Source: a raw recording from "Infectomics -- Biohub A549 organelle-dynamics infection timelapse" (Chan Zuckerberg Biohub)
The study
A collection of live A549 human lung adenocarcinoma cells carrying fluorescent reporters, filmed by light-sheet and label-free microscopy with or without flavivirus infection to follow organelles over time. With this marker there are 16 Zika fields (well B2) and 4 uninfected fields (well A2). Fields of one well may overlap, so they are not independent replicates.

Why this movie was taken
It is one Zika field (MOI 5, well B2), not chosen for what it shows. Left: fluorescence, green = SEC61B (endoplasmic reticulum), magenta = pAL17 (viral infection reporter). The archive labels the wells G3BP1; SEC61B is inferred from the plate name and signal pattern. From general knowledge, not the record, such sensors are anchored in the endoplasmic reticulum and move into the nucleus once cut by the viral protease. Right: label-free phase of the same field, one plane. 67 frames, 30 min apart, 3 to 36 h after infection (taking the archive's 'hours post perturbation' as the first frame); 0.227 µm per pixel. Fluorescence is a projection that may not span the full cell depth, at fixed contrast with gamma 0.7; bright parts can saturate. Bleaching, drift and focus are uncorrected.

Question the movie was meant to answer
Do the distribution of the reporter, the endoplasmic reticulum and cell shape change during Zika infection, and if so when and in which cells?

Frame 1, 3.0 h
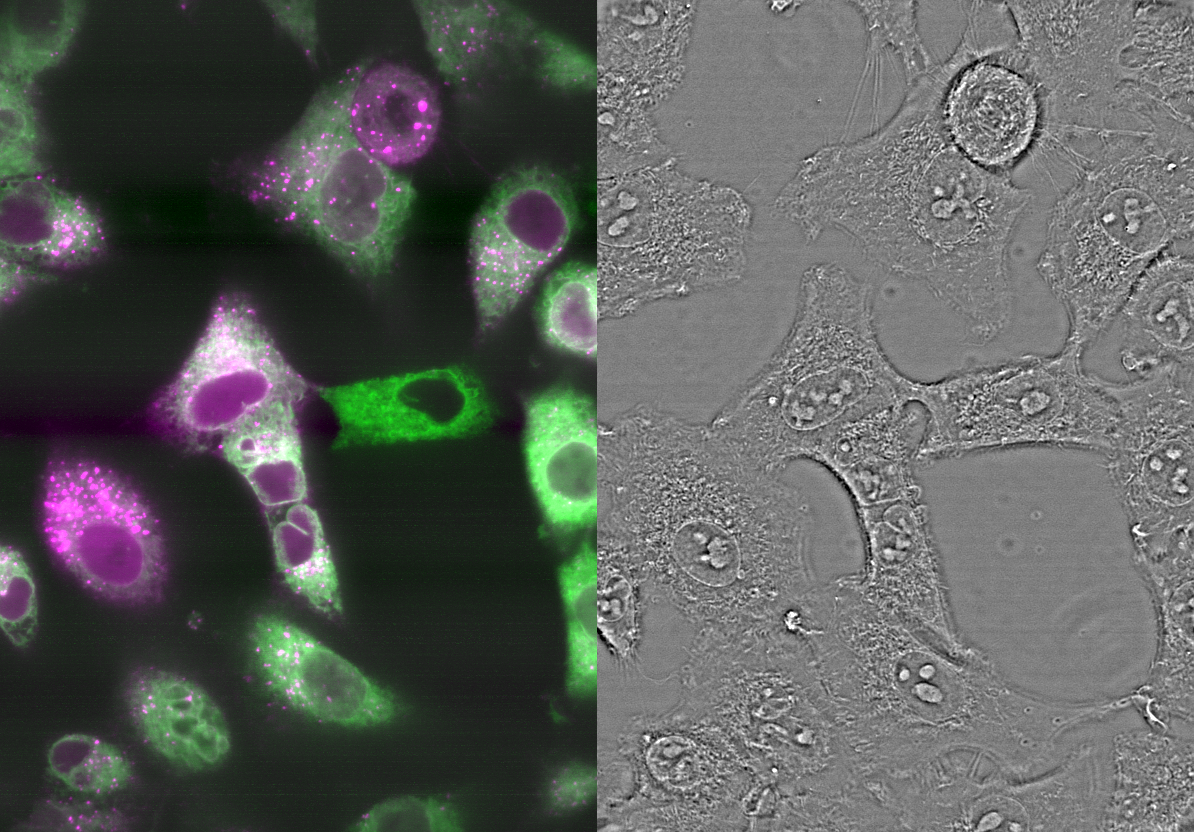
These are A549 lung epithelial cells, spread and joined into a loose sheet with open gaps. SEC61B, a subunit of the ER's protein-import channel, marks the membrane network that fills the cytoplasm and continues into the nuclear envelope, which it outlines as rims and occasional folds. Zika, known from other work, translates its polyprotein on this membrane, cuts it partly with its NS2B-NS3 protease, and remodels the ER into replication compartments. If pAL17 is an ER-anchored protease sensor, cleavage should shift it from cytoplasm to nucleus, so the experiment asks which cells make that shift, and whether ER and shape change follow.

At 3 h most cells are flat, with clear nucleoli in phase, but not all nuclei are regular. In the central chain the lowest cell has two nuclear compartments divided by an SEC61B-lined wall, the middle one carries small satellite compartments, and a lower-left nucleus is deeply folded. Lobing and micronuclei are therefore a starting condition, and uninfected cells show them at this hour too. One rounded cell beside a spread neighbour could be dividing or poorly attached. pAL17 already fills several nuclei, strongly in the central cluster. That is early for much viral protease, and uninfected nuclei also hold some reporter, though rarely as much, so it probably includes baseline leakage or cleavage. Cytoplasmic puncta may be reporter in lysosomes or aggregates. Expression also varies: one elongated cell shows SEC61B but almost no pAL17, while another shows mostly pAL17. Each cell must be compared with its own starting state.

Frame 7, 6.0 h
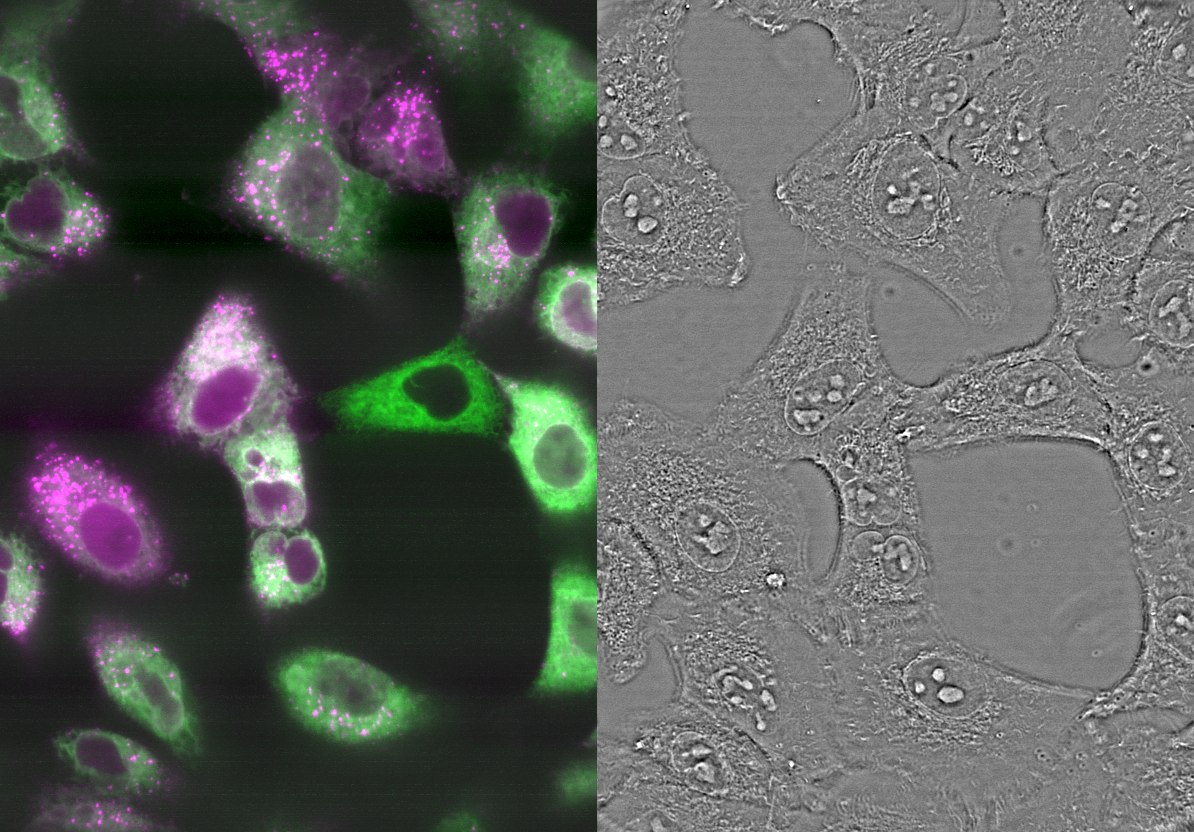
The rounded cell was in mitosis: within half an hour it becomes two daughters, which then spread and flatten against their neighbours by 6 h. Its weak SEC61B signal reveals little about its ER. The pAL17 puncta, scattered through the mitotic cell, gather beside each new nucleus at 3.5 h, then disperse again as the daughters spread. Lysosomes or other endosomal vesicles drawn along microtubules toward the centrosome would behave this way, which supports a vesicle identity over fixed aggregates but does not prove it. This rounding was therefore cell division, not a cytopathic effect.

The lowest cell of the central chain retracts its tail by about 4 h and becomes compact, while others shift their edges, as motile A549 cells do. Cells with nuclear pAL17 at 3 h still have it, the strongly SEC61B-positive cell's nucleus remains nearly reporter-free, and no spread cell clearly gains nuclear signal. SEC61B networks and nuclear rims show no obvious reorganization. Early replication could still be under way below what these markers reveal.

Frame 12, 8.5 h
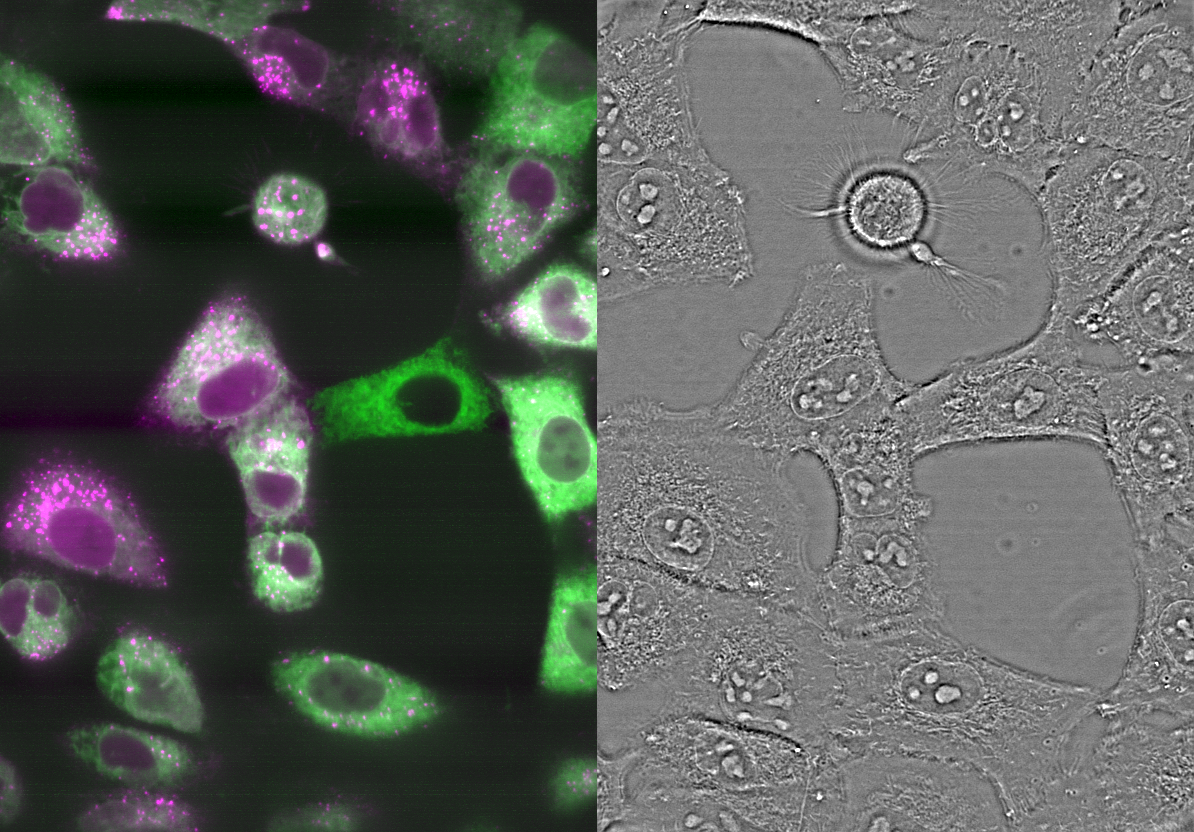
A large spread cell at the edge of the upper gap rounds up abruptly, probably to enter mitosis. It is still flat with a distinct nucleus at 7.0 h; by 7.5 h it has pulled in its margins, leaving radiating retraction fibres and a thin tail, and by 8.0 h it is a sphere. In other cells, cortical actomyosin tension and rising internal pressure drive such rounding while adhesions are dismantled.

The nuclear compartment loses its moderate pAL17 signal as the cell rounds, and the SEC61B-poor centre becomes smaller and irregular. Nuclear envelope breakdown, with ER membrane kept out of the spindle and chromosome region, would explain this, so the loss does not argue against protease cleavage. The cell shows no extensive blebbing, but has not divided by 8.5 h, so early death or detachment remains possible.

Elsewhere, nuclear pAL17 stays in the cells that already had it, the strongly SEC61B-positive cell's nucleus stays nearly empty, and ER networks show no clear infection-like reorganization.

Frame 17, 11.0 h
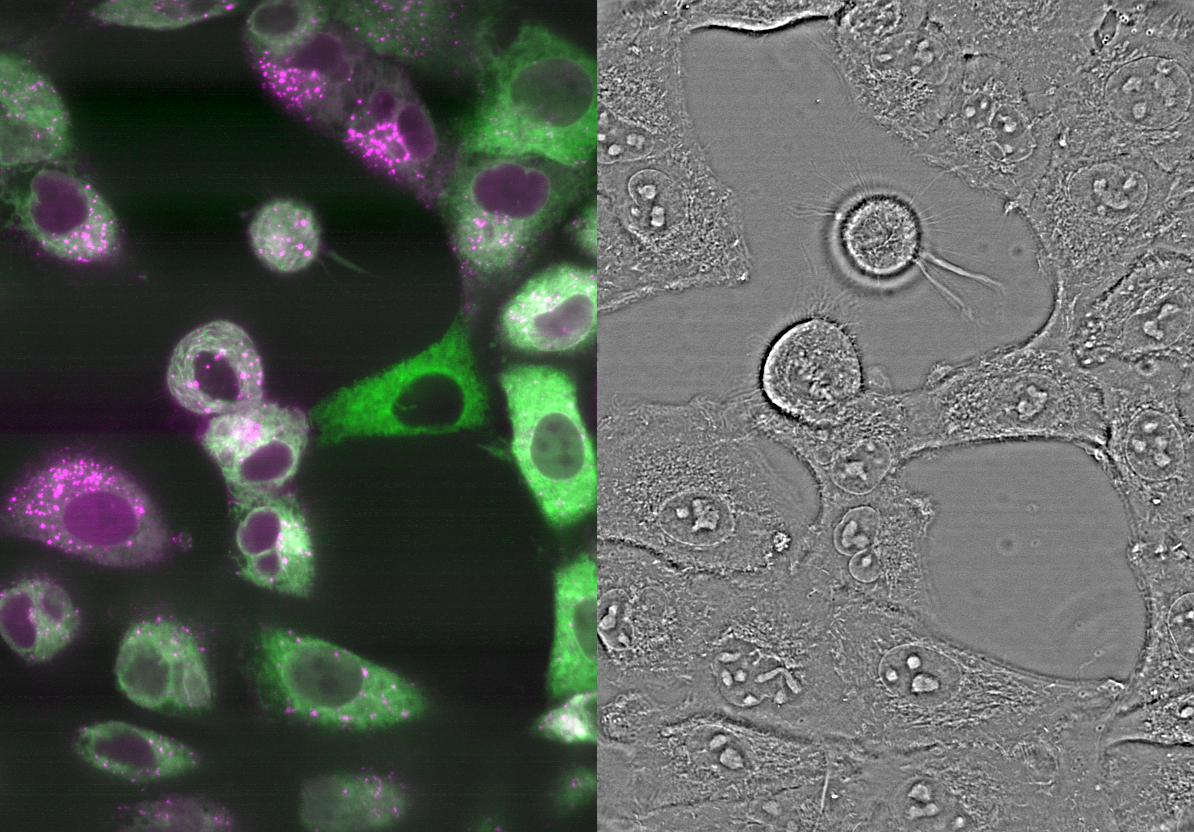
The top cell of the central chain enters mitosis. At 10.0 h its nucleus is intact and rich in pAL17. By 10.5 h the nuclear pAL17 has dropped sharply as the boundary turns ragged and the cell retracts, and by 11.0 h the cell is round. Curved SEC61B sheets now surround an ER-poor centre, probably the spindle and chromosomes. The abrupt loss suggests a soluble nuclear pool that disperses when the envelope opens. At the upper margin, another cell rounds by 9.0 h, appears as two bodies by 10.5 h and flattens by 11.0 h, consistent with completed division.

The first sphere, by contrast, has stayed round for about 3 h without dividing, and the ER-poor centre it showed while rounding is no longer distinct, which weakens my reading of ordinary mitosis. Mitotic arrest, detachment or early death is now plausible; one cell cannot implicate Zika.

The lowest chain cell spreads again. Its two nuclear compartments, already separate at 3 h, turn so that both stand clear, with SEC61B and pAL17 puncta crowded into the bay beside them. Because this nucleus was divided before, its lobing cannot be a response to infection over these hours. No non-dividing cell clearly gains nuclear pAL17, and interphase ER shows no clear infection-like remodelling.

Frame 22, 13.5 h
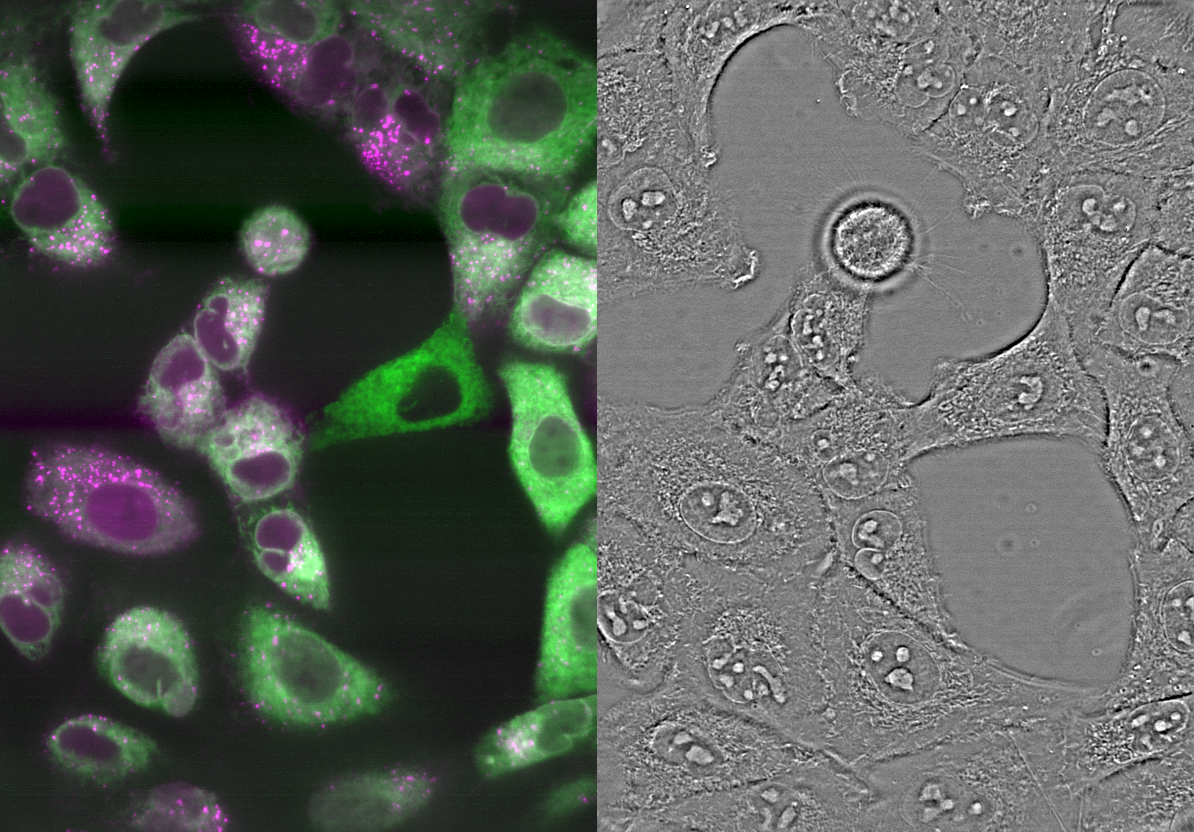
The top cell of the central chain completes mitosis, confirming that its rounding was division. It is still round at 11.5 h, becomes two daughters by 12.0 h, and these flatten by 13.5 h as nucleoli become visible in phase. pAL17 reappears in both nuclei by 12.5 to 13.0 h, while SEC61B outlines the new envelopes and their deep folds. This fits a soluble reporter pool, probably cleaved before mitosis, being re-imported once the envelopes seal; fresh viral cleavage is not needed to explain it. Puncta again gather beside each nucleus, as in the earlier division.

The isolated sphere remains undivided about 5.5 h after rounding and loses its prominent trailing fibres around 12.0 h, so its attachment is weakening. Without blebbing or fragmentation, prolonged mitotic arrest and early death remain unresolved.

The lowest chain cell gives a first hint of ER remodelling. SEC61B that was loosely crowded beside its two nuclear compartments draws together into a rounder, brighter patch between 12.5 and 13.5 h, while its nuclear pAL17 has not yet risen. A Zika replication compartment would begin this way, but so could simple crowding of ER in a narrowing cell. Elsewhere a cell extends along the upper gap's margin, probably by migration, the strongly SEC61B-positive cell's nucleus stays nearly reporter-free, and other interphase ER shows no clear change.

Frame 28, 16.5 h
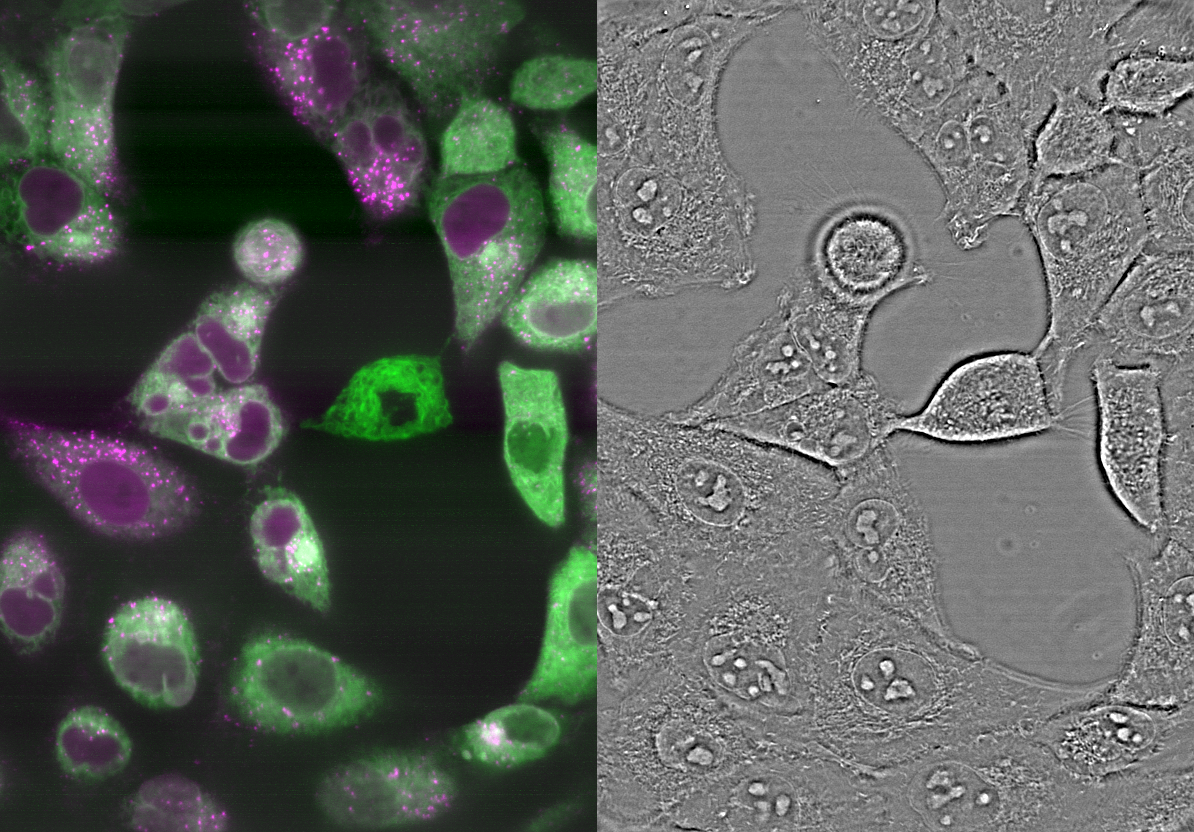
Mitosis dominates this interval. The large SEC61B-rich cell at the upper right margin retracts by 14.5 h, is round with an ER-poor centre by 15.0 h, splits into two bodies by 16.0 h, and its daughters are already spreading at 16.5 h. Its quick division contrasts with the isolated sphere, still undivided about 8.5 h after rounding; arrest or early death remains possible.

Between 16.0 and 16.5 h, two neighbours retract together. The strongly SEC61B-positive cell gathers its ER into coarse bundles around a ragged centre, while the cell beside it loses its distinct nuclear pAL17 as its envelope outline blurs. Both are probably entering mitosis, so this ER change is not evidence of viral remodelling.

The lowest chain cell, which is not dividing, is the best infection candidate. Its SEC61B patch becomes compact and very bright beside the two nuclear compartments by 14.5 to 15.5 h, and its nuclear pAL17, which had been slowly falling, begins to recover. Over the field as a whole strong nuclear pAL17 is at its weakest around now, so any later rise starts from this low point rather than from the 3 h signal. The cell below the new daughters also gathers SEC61B into a looser patch beside a nucleus that turns from indented to smooth, with slightly stronger pAL17. Zika replication could do this, but so could changes in cell shape or thickness.

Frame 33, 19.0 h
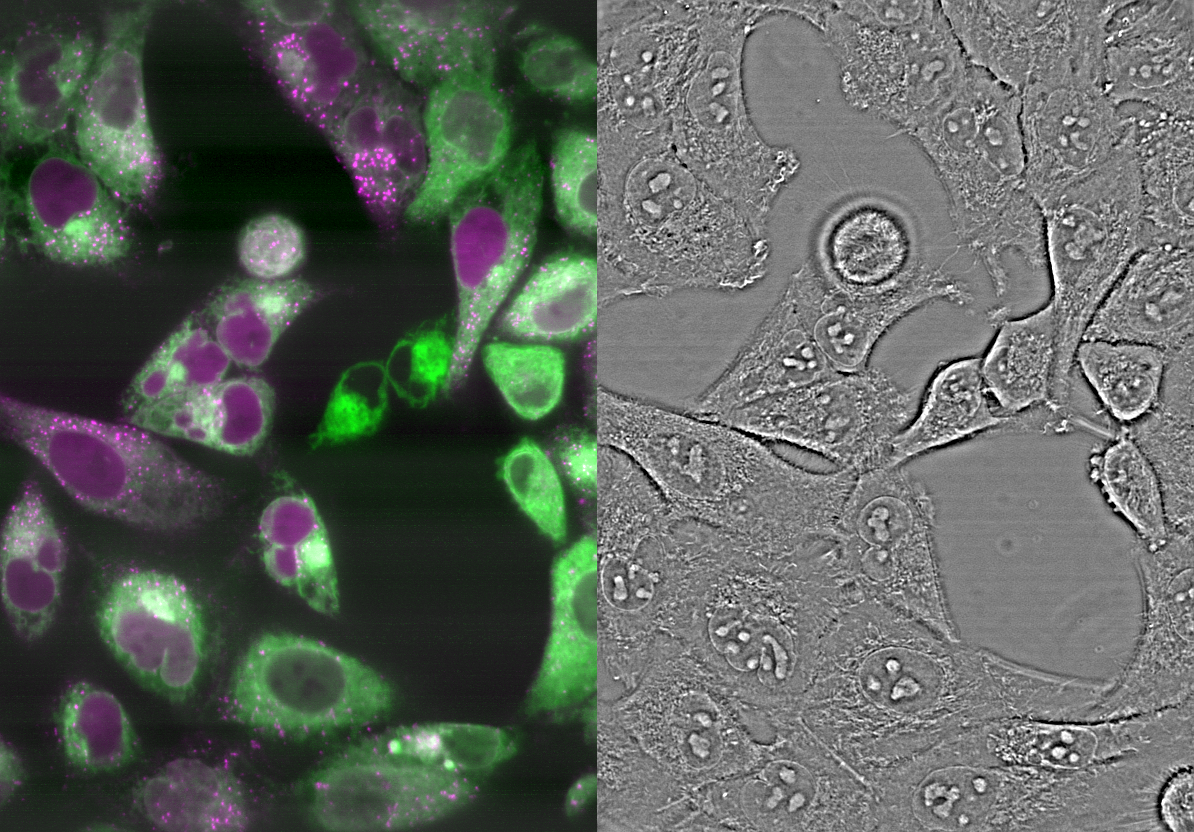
The two neighbours finish mitosis, confirming that their ER bundling at 16.5 h was preparation for division. Both are round by 17.0 h with ER-poor centres and become daughter pairs by 18.0 h. In the strongly SEC61B-positive pair, thin SEC61B rims then outline large new nuclei that face each other, and the remaining ER is packed on the far sides. These nuclei stay nearly free of pAL17.

Non-dividing cells now give a stronger infection signal. In the lowest chain cell both nuclear compartments brighten, the larger by about half since 13.5 h, beside a now saturated SEC61B patch; the smaller one also turns further into view. Compact juxtanuclear SEC61B patches appear or brighten in the upper-left cell, in the other chain cells and in the indented-nucleus cell at lower left. Zika gathers the ER into a rounded compartment beside the nucleus in other human cells (PMC13517270), and uninfected fields at these hours show no such rise in nuclear reporter, so infection is the likeliest cause, though SEC61B overexpression may exaggerate the patches. The elongating cell right of the upper gap nearly doubles its nuclear pAL17 while keeping a looser patch; narrowing could contribute there.

The isolated sphere remains undivided after 11 h.

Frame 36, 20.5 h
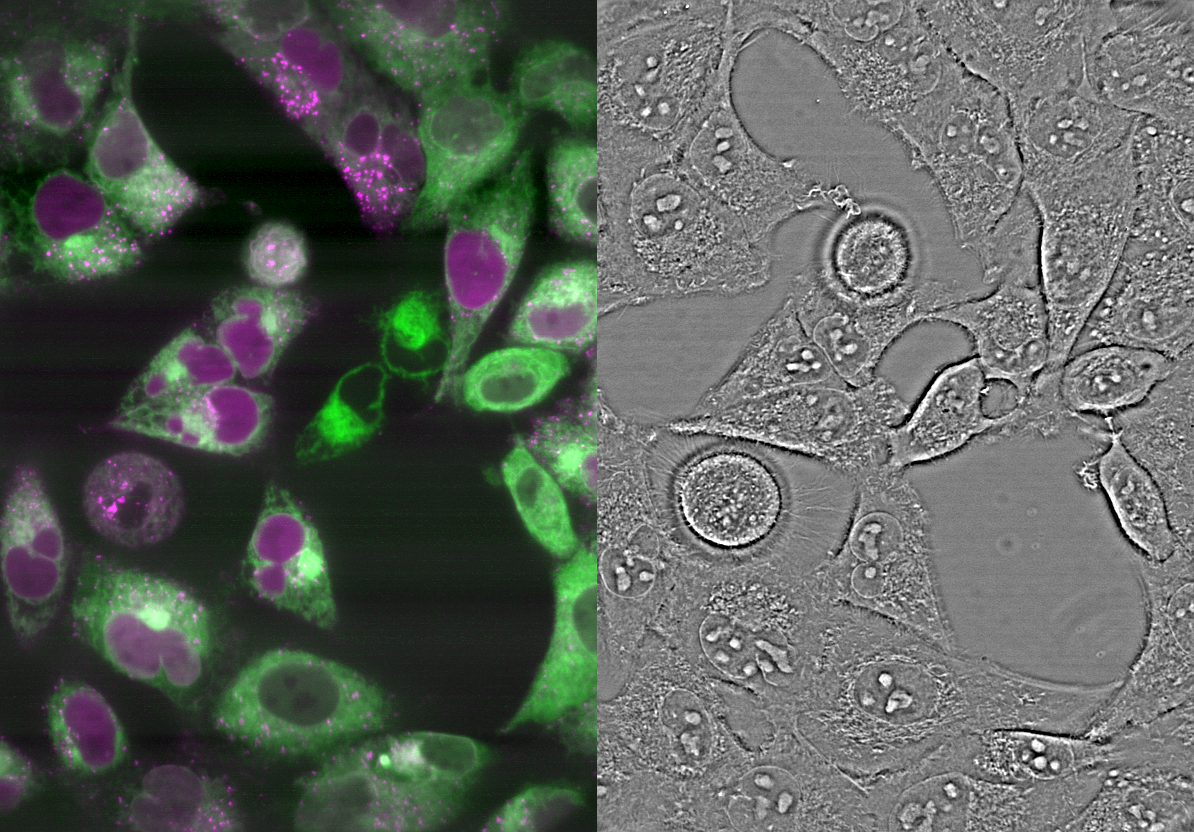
The large, SEC61B-poor cell beside the central chain is probably entering mitosis. It is flat with nuclear pAL17 at 19.0 h; by 19.5 h that pool has dispersed and the cell is retracting, and by 20.0 h it is a sphere held by radiating retraction fibres. pAL17 puncta gather around the reporter-poor centre, probably the chromosome and spindle region, then cluster toward one side. It has not divided by 20.5 h.

In non-dividing cells, the compact SEC61B patches persist, and the one in the indented-nucleus cell at lower left condenses further. Stability over 1.5 h favours a real perinuclear ER accumulation over flicker, though not specifically a viral compartment. A cell at the right margin, just above the newly divided pair, has been gaining nuclear pAL17 since about 18.5 h. It has stayed in interphase since 3 h, so re-import after division cannot explain the rise; fresh cleavage, new reporter or greater import can.

The strongly SEC61B-positive daughters keep their ER packed on their outer sides and their nuclei nearly pAL17-free. The isolated sphere remains undivided after about 12.5 h, making normal mitosis very unlikely.

